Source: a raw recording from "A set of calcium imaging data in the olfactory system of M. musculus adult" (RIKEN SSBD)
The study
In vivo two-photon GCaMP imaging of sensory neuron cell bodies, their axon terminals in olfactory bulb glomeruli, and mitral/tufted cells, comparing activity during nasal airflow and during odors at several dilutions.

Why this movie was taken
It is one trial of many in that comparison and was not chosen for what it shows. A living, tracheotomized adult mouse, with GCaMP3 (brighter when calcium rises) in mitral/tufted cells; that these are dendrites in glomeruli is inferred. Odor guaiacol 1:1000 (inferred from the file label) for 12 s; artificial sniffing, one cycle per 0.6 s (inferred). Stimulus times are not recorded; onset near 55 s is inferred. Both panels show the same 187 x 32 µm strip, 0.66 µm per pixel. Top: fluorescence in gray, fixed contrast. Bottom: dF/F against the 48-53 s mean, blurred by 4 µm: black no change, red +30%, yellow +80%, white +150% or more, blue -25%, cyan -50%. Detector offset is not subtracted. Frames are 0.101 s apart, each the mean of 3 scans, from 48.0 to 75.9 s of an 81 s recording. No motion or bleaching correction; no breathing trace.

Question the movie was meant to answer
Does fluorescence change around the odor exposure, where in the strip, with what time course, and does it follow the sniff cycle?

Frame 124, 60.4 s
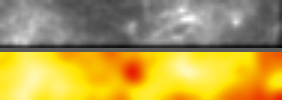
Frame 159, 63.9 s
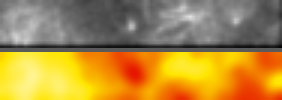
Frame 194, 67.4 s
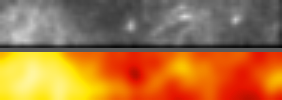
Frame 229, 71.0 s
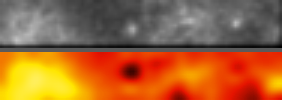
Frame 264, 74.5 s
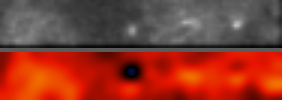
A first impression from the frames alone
The group recruited later by odor peaks earlier in each sniff. Seen: the slower group reached strong activity about 2 s after the core. From about 60 s, however, its pulses peak about 0.15 s before the core's (or 0.45 s after, in a repeating cycle), through the odor and the recovery. My notes give 0.13-0.16 s in repeat trials. Known: sniff latency usually reflects receptor affinity and drive, so a late-recruited, weakly pulsing group would be expected to peak late. Inference: slow recruitment and sniff phase may be set by different mechanisms. Examples are slow odor build-up or integration for recruitment, and inhibition that truncates the pulse early for phase. If the true relation is a 0.45 s lag, the group is simply late and the paradox disappears.

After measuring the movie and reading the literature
Slow odor group peaks before its fast neighbor
When a mouse smelled guaiacol, a patch of olfactory bulb that took about 2 seconds to switch on then peaked about 0.11 seconds before its fast-responding neighbor in 80 of 81 artificial sniffs, its signal starting to fall as the neighbor's rose; with a single sniff rate this cannot be told from a long delay after the sniff before.

The decisive tests, a second sniff period, recorded airflow and odor, and sensory-terminal imaging, cannot be run on these files. What follows is one field and one odor, over four trials.

Two regions respond differently to guaiacol. The core jumps within one sniff, adapts and pulses strongly. The left-hand group reaches half its level 1.8-2.0 s later and carries smaller pulses on a high plateau. From 4.6 s after onset the slow group's peak comes just before the core's in 80 of 81 cycles, against 1 of 81 for a control patch of the fast region. The mean lead is 0.106-0.123 s, shrinking slightly from trial 26 to 29; rise and trough lead as well. The reader's 0.15 s is closer to the fundamental phase. The movie's frame averaging did not make this: a simulation with the same sampling recovers leads to 1 ms, both regions share rows and frames, and removing spill from the core enlarges the lead.

One of the reader's refuting conditions, that the lead vanishes when the rise is measured, fails. The other, sniff period, stays open: with a 0.601 s cycle the same relation is a 0.48-0.49 s lag. Evidence leans to lag at odor onset, where nothing in the slow group precedes the core and its first clear peak trails a core peak by about 0.4 s; before odor it lags weakly. During recruitment the estimate depends on method: near antiphase by fundamental, 0.14-0.18 s by detrended peak.

The slow group's fall begins around the core's upstroke, with its steepest point 0.04 s after it early and 0.11 s late. This drift, and a similar fall time in the intermediate region, count against a strict or unique lock. In the cycle 12.2 s after onset, probably odor end, the fall is lost in 4 of 4 trials and in none of 77 other late cycles, while the core pulses almost as before.

I infer, without a test, that phase here reflects a sniff-timed pause, partly separate from slow build-up. It could be inhibition, block of sensory neurons or just the end of excitation; the core cannot easily be its sole source. If the lag reading holds, the paradox of 'recruited late, peaking early' largely dissolves.

Facilitating responses and glomerulus-specific latencies are known (PMC8059884), as is suppression of later glomeruli by earlier ones (PMC12236928), though receptor blockade left within-sniff glutamate timing largely unchanged (PMC8578712). The probable source, Iwata et al. 2017, could not be opened. What is left as new is the combination of late recruitment with an early peak, and the lost fall near odor end.

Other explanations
1. Pure lag: slow group excited late, peaking about 0.48 s after the core. For: at odor onset no slow event precedes the core; the first clear slow peak (+1.2 s) is about 0.4 s after the core peak at +0.78 s; pre-odor lag is positive. Against: the path through recruitment is a ramp with weak pulses and is method-dependent. About 0.45; compatible with the pause explanation.
2. True earlier excitation in each sniff: rise and trough lead too, but nothing leads at odor onset. About 0.2.
3. Imaging or analysis artefact: same rows and frames for both regions, sampling simulation accurate to 1 ms, control edge 1 of 81, spill correction enlarges the lead. Under 0.05.
4. Indicator saturation: a monotonic nonlinearity cannot move a peak, but different firing durations or calcium kinetics could shift peaks between regions. About 0.1 for part of the lead.
5. Brain motion: unlikely for the odor pulses; not excluded for the tiny pre-odor modulation.

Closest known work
Nearest: PMC8059884 (opened, passages read). Same: glutamate input to mitral/tufted dendrites shows glomerulus- and odor-specific inhalation latency and, separately, adapting or slowly facilitating responses; high concentration recruits slow rises in other glomeruli. Different: the passages read do not describe a late-recruited glomerulus peaking before the fast one, or a fall lost near odor end. These two specifics are all that is left as new, in one field.
PMC12236928 (preprint, passages read): later-activated glomeruli's mitral/tufted cells are suppressed by earlier ones for over 180 ms; similar timing, different test, no facilitation.
PMC8578712 (passages read): blocking GABA-B or multisynaptic excitation changes within-inhalation glutamate timing little, slow dynamics modestly. This supports separate control of the two timescales but counts against presynaptic inhibition as the source of timing.
PMC6597857 (passages read): mitral/tufted inhalation latency and duration more diverse than sensory input.
PMC7378796 (passages read): odor-evoked phase advance in mitral cells; cites Iwata 2017.
PMC6397952 (passages read): responses to concentration decrements across sniffs.

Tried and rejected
Rejected as causes of the lead: core spill, peak-only effect (upslope and trough lead too), sampling at 6 frames per cycle (simulation), within-region measurement bias (edge 1 of 81), gradual travelling wave (phase maps show two regions).
Failed or unresolved: lead versus 0.48 s lag from onset and offset; 'antiphase during recruitment' depends on method; the gap region is a probable mixture, less consistent (12-20 of 20-21 cycles earlier per trial) and with poorly defined early fall times; the small late spot at the right edge is too noisy to phase. My earlier statement that the fall is tied to the upstroke is narrowed: it drifts by 0.07 s.

